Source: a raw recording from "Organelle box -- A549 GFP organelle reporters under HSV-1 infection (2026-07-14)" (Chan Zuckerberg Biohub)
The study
Live A549 human lung adenocarcinoma cells, each well carrying one GFP-tagged organelle marker, are left uninfected or infected with mCherry-tagged herpes simplex virus 1 (HSV-1) at MOI 3 and imaged on a spinning-disk confocal every 3 hours.

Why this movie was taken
It is one uninfected control field (well A1) of many, for comparison with infected fields of the same marker at the same fixed contrast. Top left: GFP-tagged NCLN, an endoplasmic reticulum marker, as a maximum projection that may not span the cells' whole depth. Top right: label-free phase, one plane. Bottom left: the virus's mCherry channel, one plane; no virus was added here. Bottom right: Hoechst (DNA), one plane. 0.351 µm per pixel. Seven frames, at 0, 3, 6, 9, 12, 15 and 18 h after virus was added to the infected wells. Cells can move, divide or detach unseen between frames. Fluorescence is reduced in size, shown with gamma 0.7 and can saturate; bleaching, drift and focus are uncorrected. The field was not chosen for what it shows and may be uneventful.

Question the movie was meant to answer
Without virus, what do the ER reporter, cell shape and cover, and nuclei look like over 18 h, and does anything change?

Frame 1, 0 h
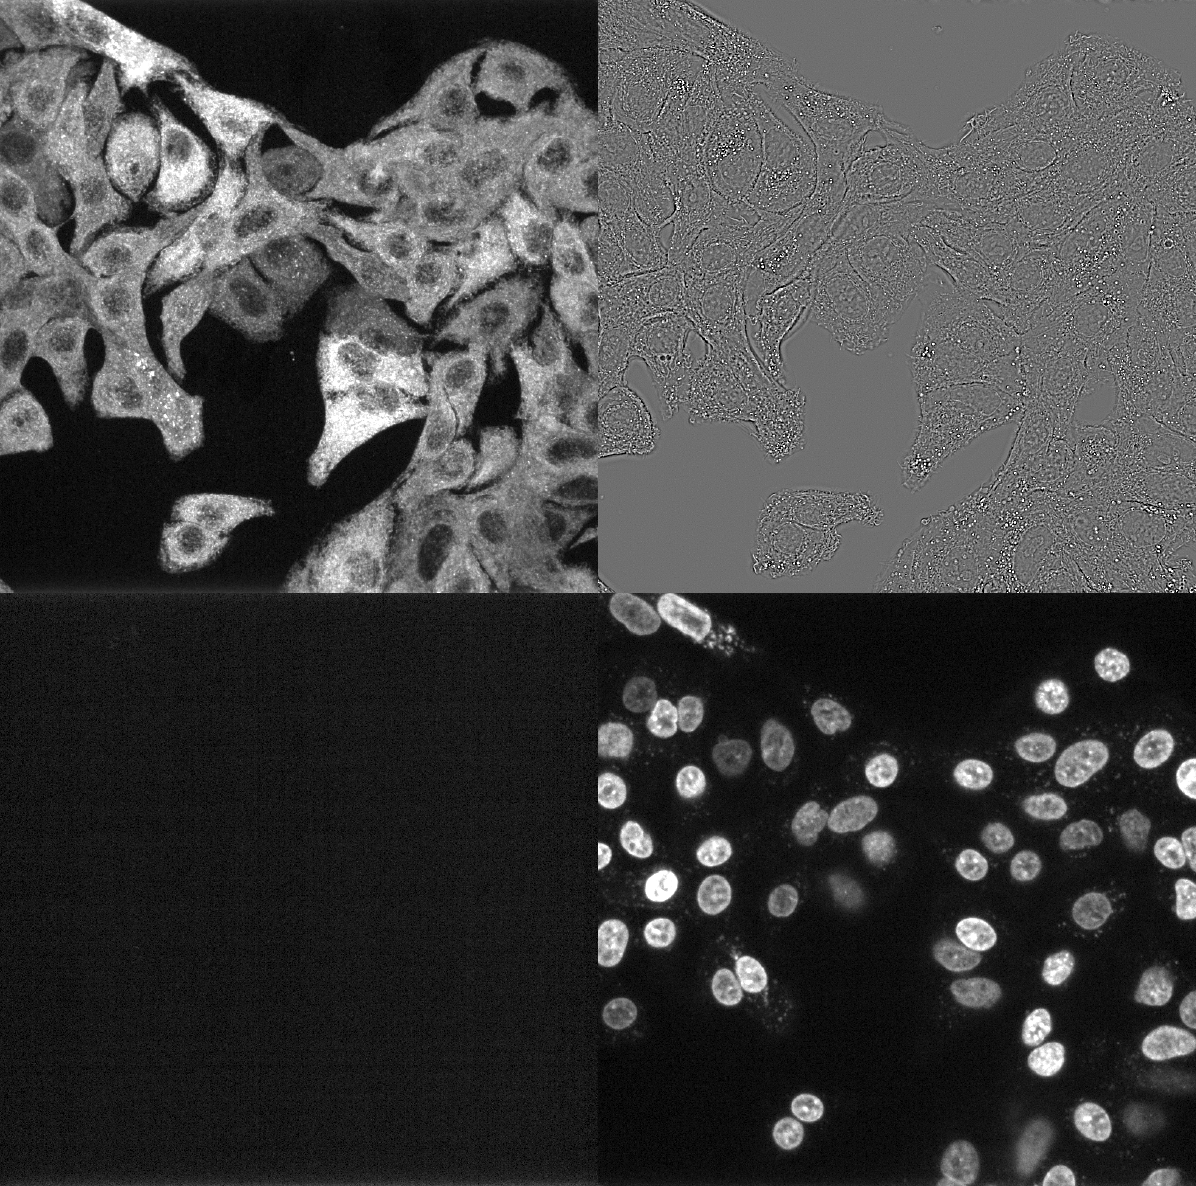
These A549 cells are growing as an incomplete epithelial sheet, spread and attached, with open substrate still available for migration and division. Each cell's endoplasmic reticulum is a continuous membrane system that includes the nuclear envelope and makes, folds and exports membrane and secreted proteins. NCLN (nicalin) is a membrane protein that, from other work, belongs to a ribosome-associated translocon complex helping multipass proteins insert, so its GFP tag marks ER membrane rather than secretory activity. HSV-1 replicates in the nucleus and uses ER-made glycoproteins and nuclear membranes; this virus-free field shows what the cells do without it.

At the start, the ER reporter fills the cytoplasm out to the tapered edges and is weaker over the nuclei, with a perinuclear rim in some cells. Its level varies severalfold between neighbours, probably reflecting unequal expression and cell thickness. One cell bordering the gap carries bright puncta, which could be ER clusters or tagged protein in another compartment. Most nuclei are smooth ovals with textured chromatin, and none is clearly in mitosis. The close nuclear pair in the isolated two-cell island may be recent sisters. Faint Hoechst specks outside nuclei could be dye trapped in acidic organelles. The mCherry channel shows no cell-shaped signal, as expected without virus.

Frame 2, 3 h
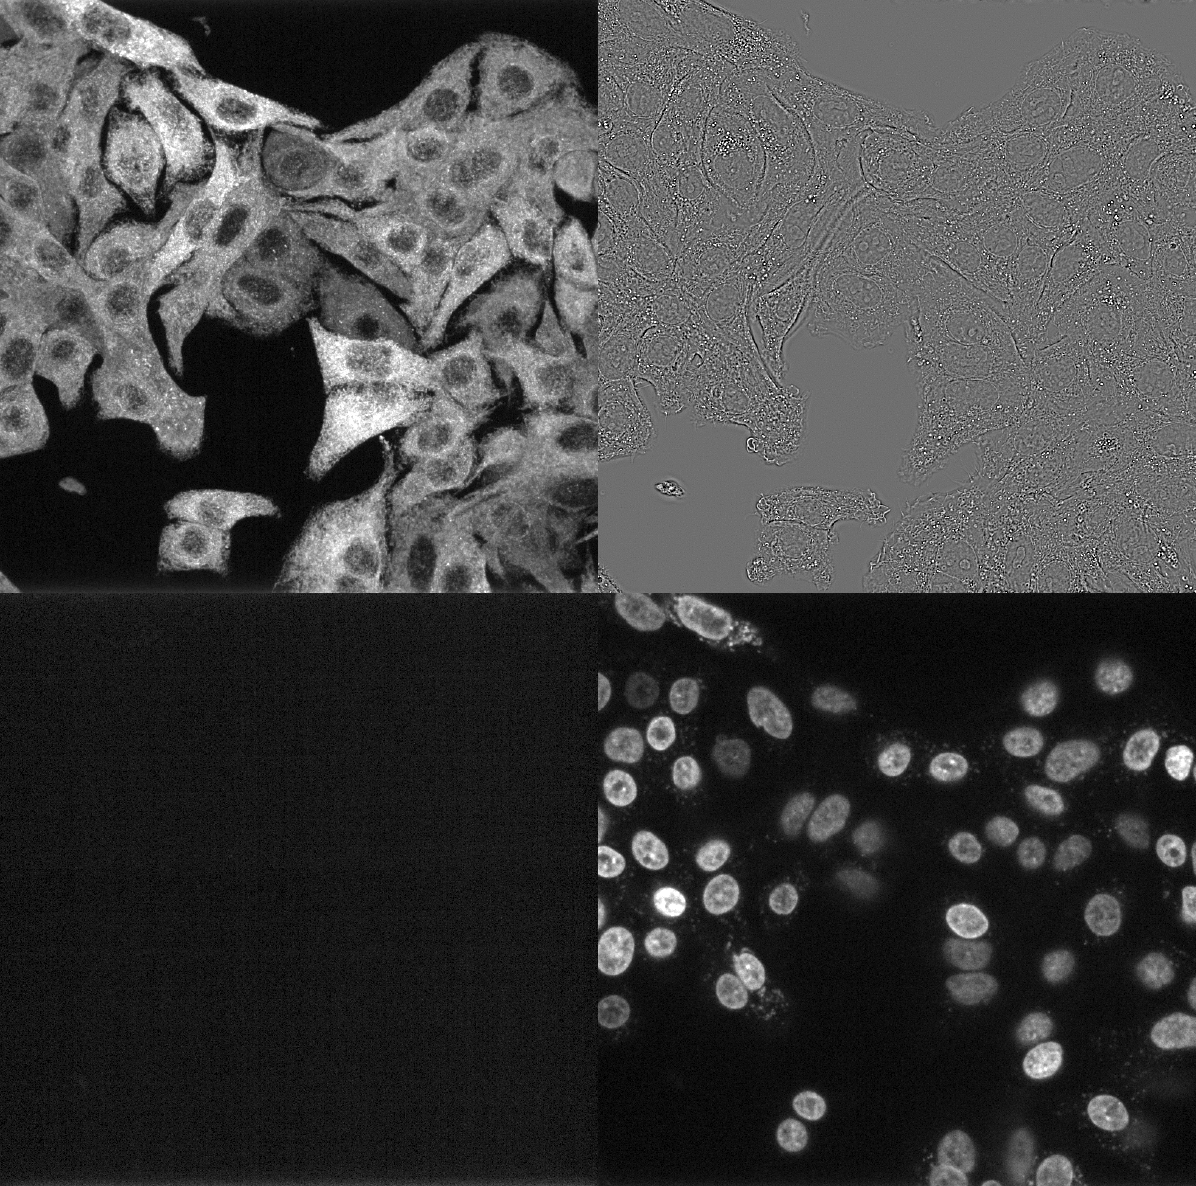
The uninfected cells are spreading and rearranging within the sheet, with cells at free edges extending into small openings while the main gap persists. Along the upper margin, a strongly NCLN-positive cell has extended a tapered process across a small opening, and a slit near the neighbouring lobe has largely closed. Nuclei shift less than about one diameter, so this is probably lamellipodial crawling constrained by neighbours. The ER extends with the cells and stays continuous to their edges, as expected for a network carried along and remodelled by microtubules.

No nucleus is clearly mitotic, and the island's close pair persists. Hoechst is softer and dimmer in several nuclei, which focus or bleaching could explain. In the gap-bordering cell, NCLN puncta persist at about the same contrast. Hoechst specks lie in the same part of that cell but overlap the puncta only weakly, and many puncta near its edge have no speck, so the two are not clearly the same organelle; ER clusters remain possible. A new small NCLN-positive body in the gap lacks visible DNA, so it is probably a cell fragment.

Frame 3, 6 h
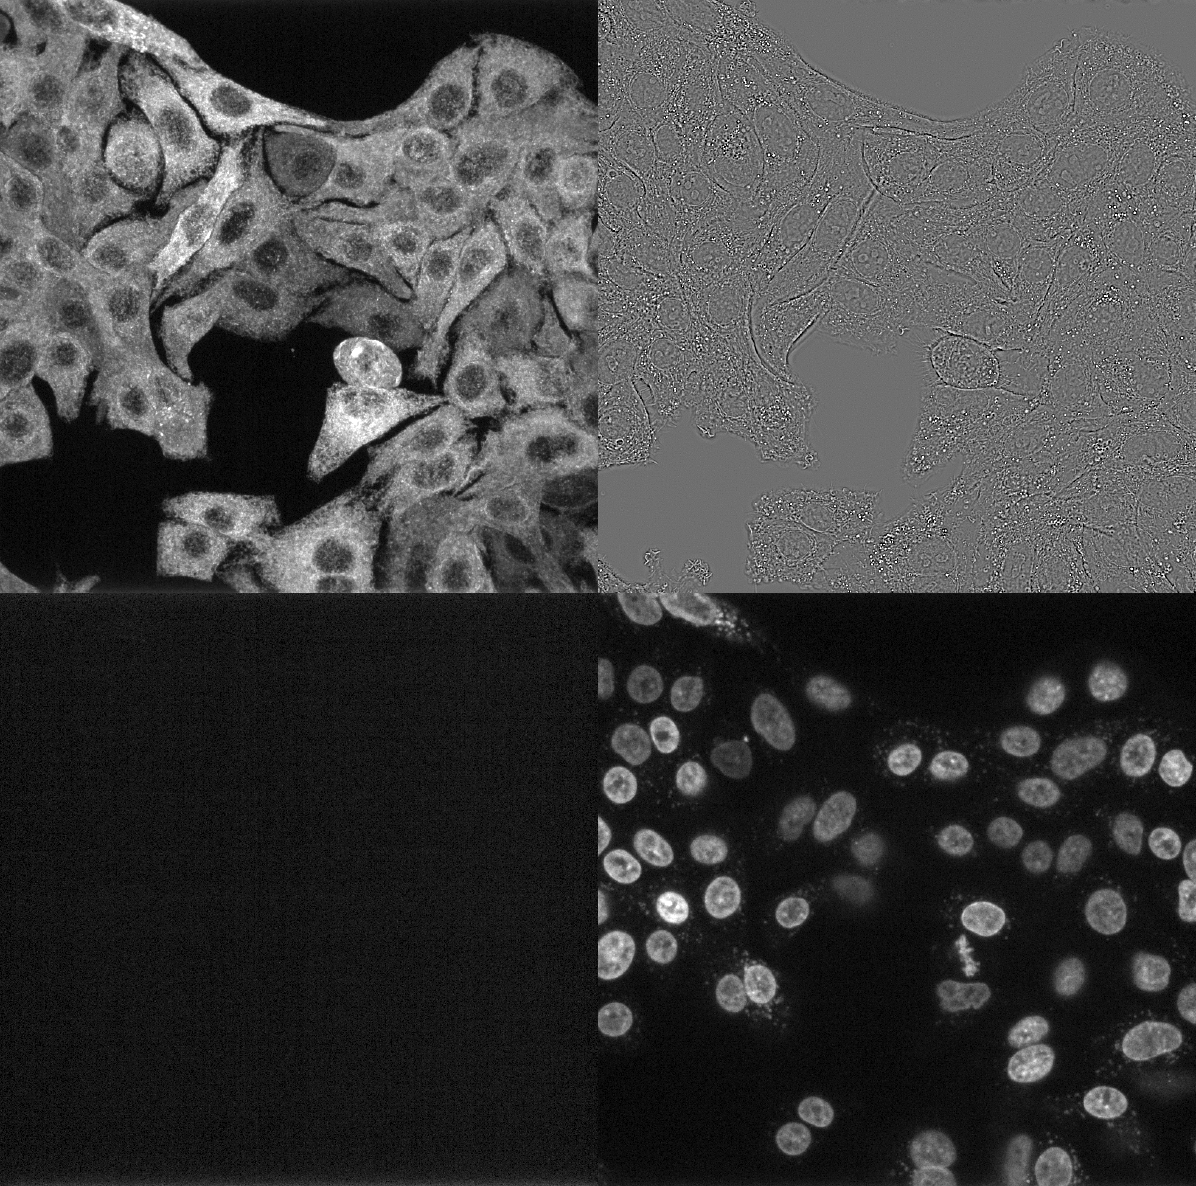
One uninfected cell has entered mitosis. The upper member of the strongly NCLN-positive pair at the gap has rounded into an oval, and its nucleus has been replaced by condensed chromosomes in a narrow, ragged plate, so it is in late prometaphase or metaphase. Cortical actomyosin and rising internal pressure normally drive rounding; the fine spikes around this cell in phase are probably retraction fibres holding it to the substrate. With its nuclear envelope presumably dismantled into the ER, NCLN now concentrates at the cell's edge and in a bright patch beside the chromosomes. In other dividing cells, ER is cleared from chromosomes, but greater thickness also raises projected signal.

The two-cell island has spread and now meets the large cell beside it, probably by both crawling, which bridges part of the gap. Elsewhere NCLN remains reticular-to-diffuse around interphase nuclei, and mCherry stays blank, so these changes need no virus. The presumed fragment has left its earlier position.

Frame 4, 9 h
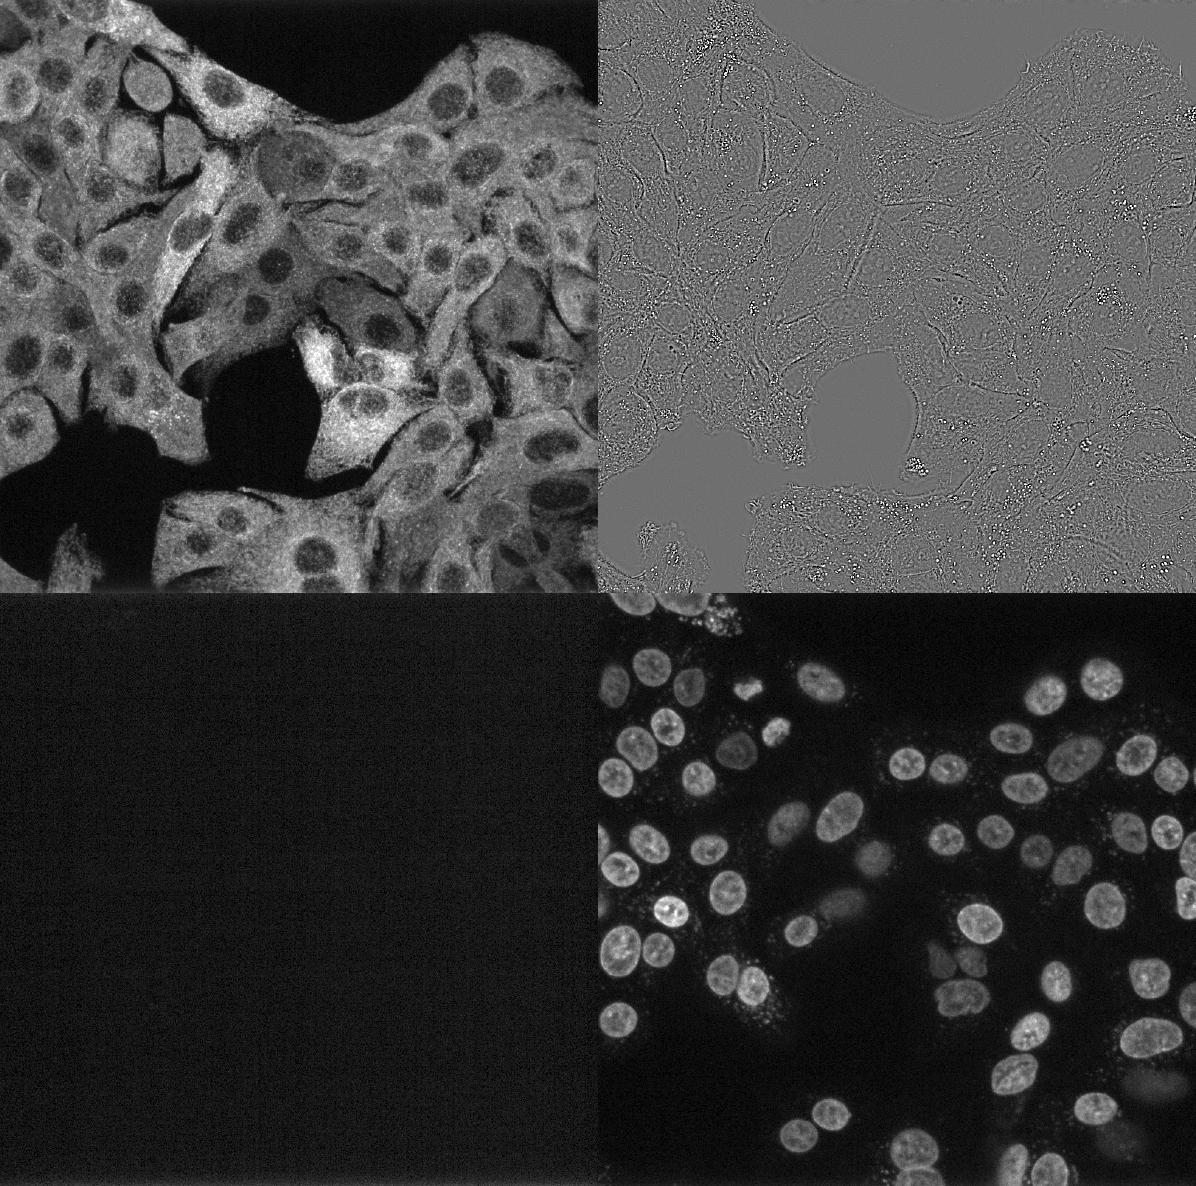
The uninfected cells are completing divisions and respreading. The metaphase cell at the gap has become two daughters, each with a small, dim interphase-like nucleus where the plate had been, so it passed anaphase and cytokinesis within this interval. The daughters have flattened, one extending along the gap margin and the other into the sheet. They remain strongly NCLN-positive, consistent with ER being partitioned between them rather than rebuilt from scratch. NCLN is again weaker over their nuclei, as expected once ER-derived membranes re-enclose the chromatin.

A second cell, near the upper margin, has also divided: its large oval nucleus has been replaced by two compact, irregular chromatin masses in separate, rounded cells. Their condensed DNA suggests telophase or very early G1, so this division is probably more recent.

The gap narrows as its upper margin advances, the former island becomes more continuous with its neighbour, and another cell extends in from the field's edge. Both crawling and added cells probably contribute. mCherry remains blank.

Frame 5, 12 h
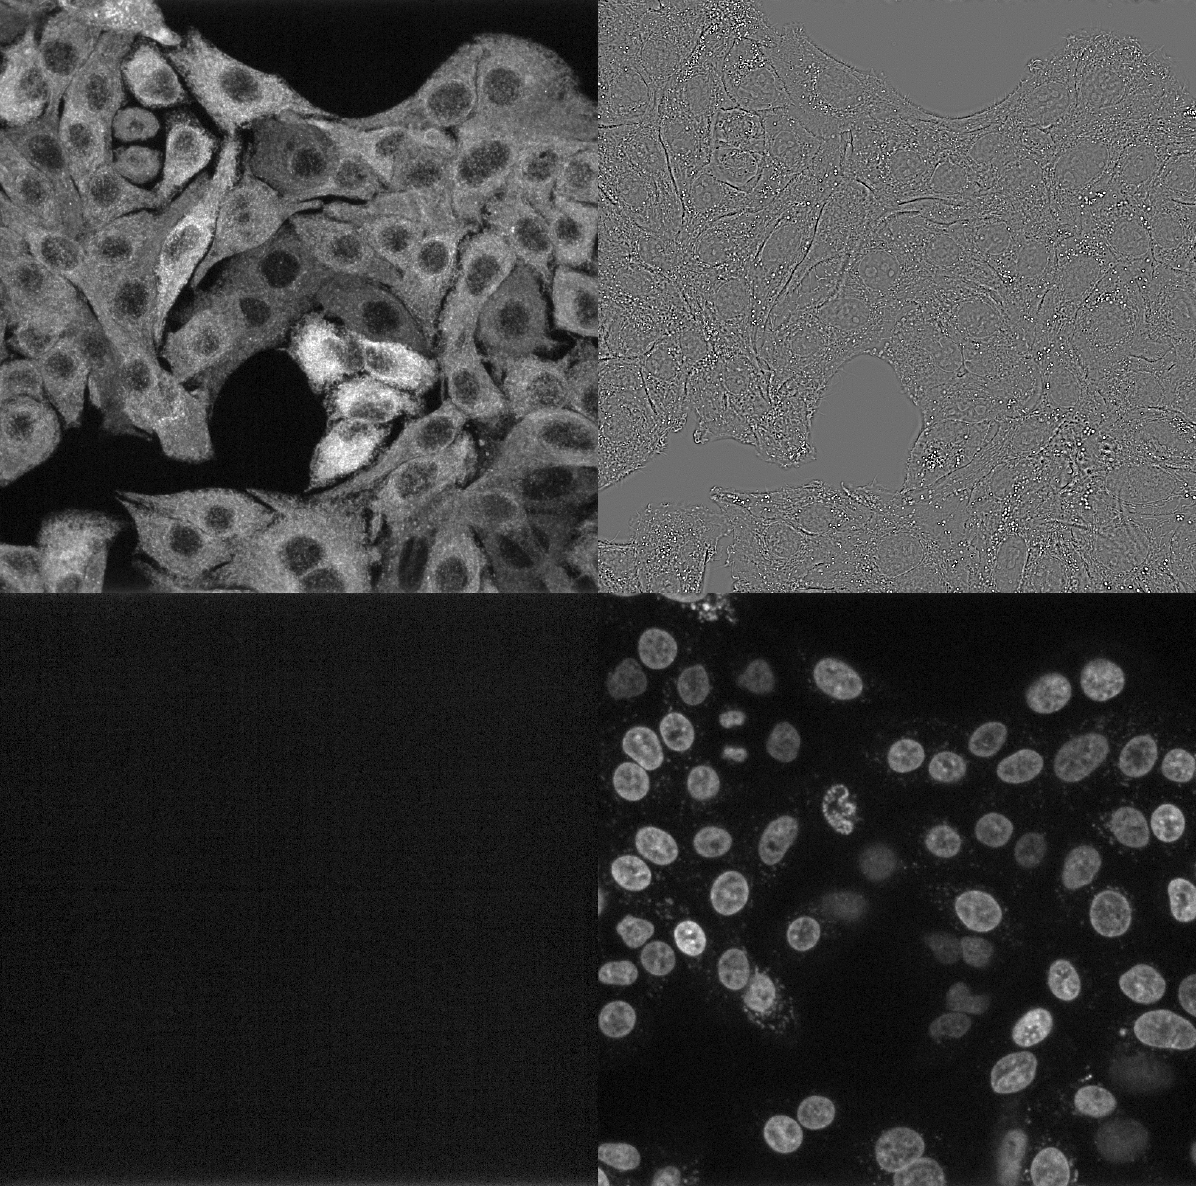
The uninfected sheet is still cycling, with several cells caught at different points in division. The strongly NCLN-positive cell below the two daughters at the gap appears to have divided unseen: its lobed nucleus is replaced by two nuclei in separate, equally bright cells, making a probable clone of four. Their shared brightness fits inherited high expression, though compact shape also raises projected signal. Near the left edge, a cell with a large nucleus of about 290 µm² has also apparently divided unseen, leaving two nuclei of about 100 µm² each with NCLN-weak areas of their own.

Near the upper margin, the earlier telophase daughters now have larger, smoother nuclei and tapered cell bodies, so they have decondensed their chromatin and respread in G1. Between them, a cell that was rounded at 9 h has become two small rounded cells with parallel chromatin bars, probably in telophase. Closer to the gap, another nucleus has condensed into thread-like clumps and NCLN partly fills its formerly weak nuclear area, suggesting prometaphase with nuclear-envelope breakdown.

Cells below the gap extend into its outer arm, while its rounded central part barely closes. mCherry remains blank.

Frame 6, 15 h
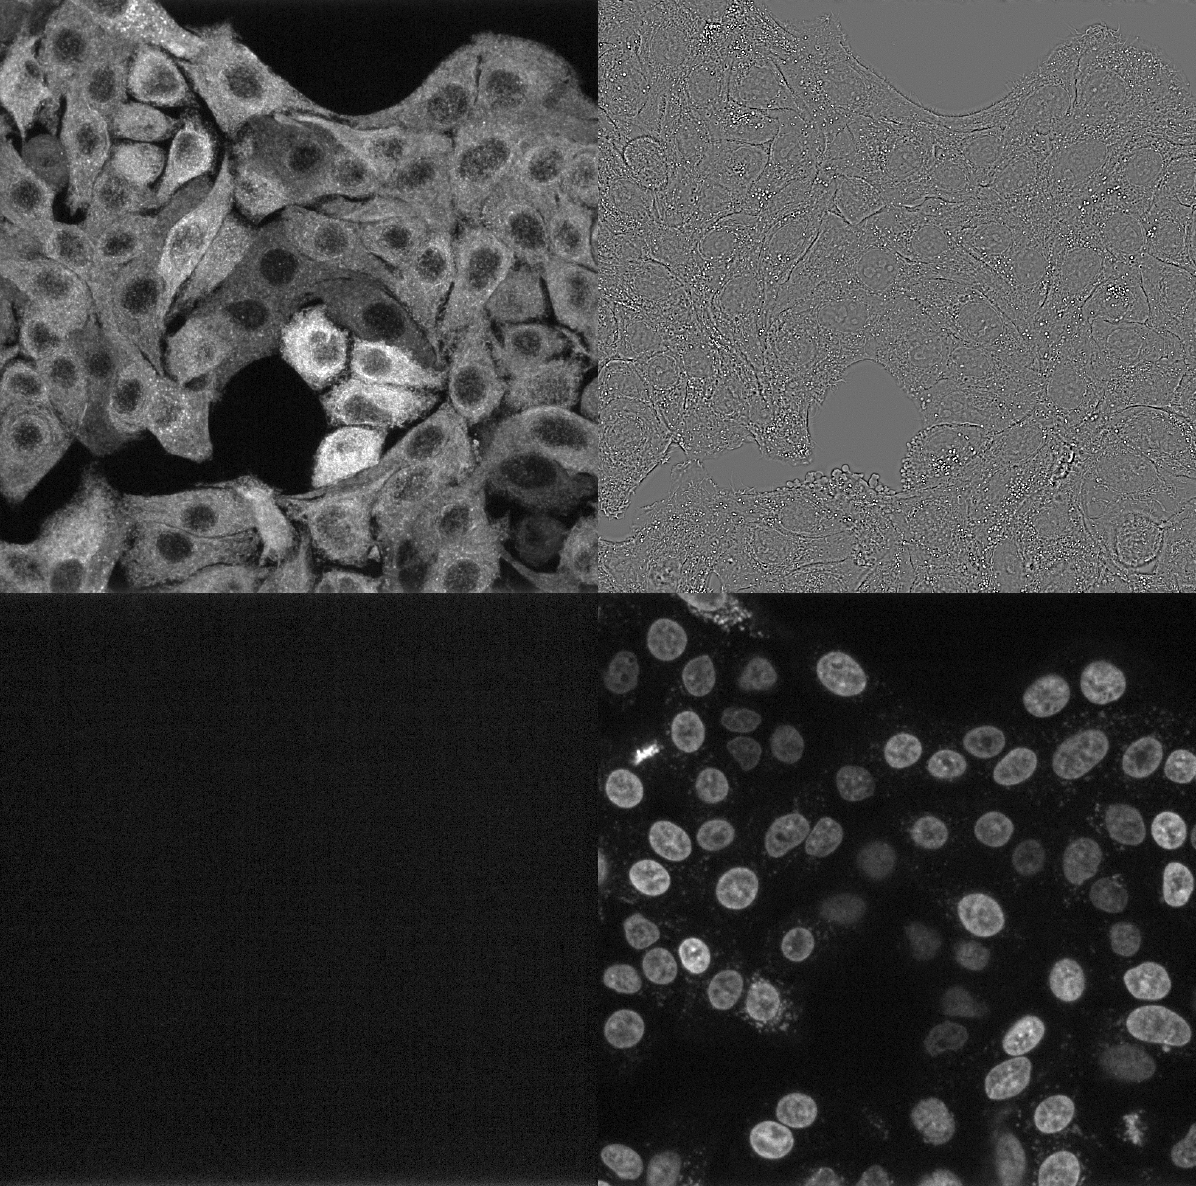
The uninfected sheet is still proliferating. Near the gap, the cell that looked prometaphase at 12 h has been replaced by two cells with smaller interphase nuclei on either side of its old position, which supports that reading. A weakly NCLN-positive cell on the far side has also divided unseen, its large nucleus giving way to two small ones. The telophase pair has respread with smooth nuclei, as expected once chromatin decondenses in G1.

Two more cells have rounded: one near the field's edge has a compact metaphase-like plate, the other clumped chromosomes, probably prometaphase or metaphase. Both are dim in NCLN, so expression level can outweigh the signal gain from rounding. The probable clone of four stays equally bright, with nuclei and borders now clearer.

Cells narrow the gap's outer arm, while its rounded centre barely changes. Its lower margin is now blebbed beside a narrow NCLN-positive body without a clear nucleus, perhaps a contracting cell edge; cell injury is possible but unproven. mCherry remains blank.

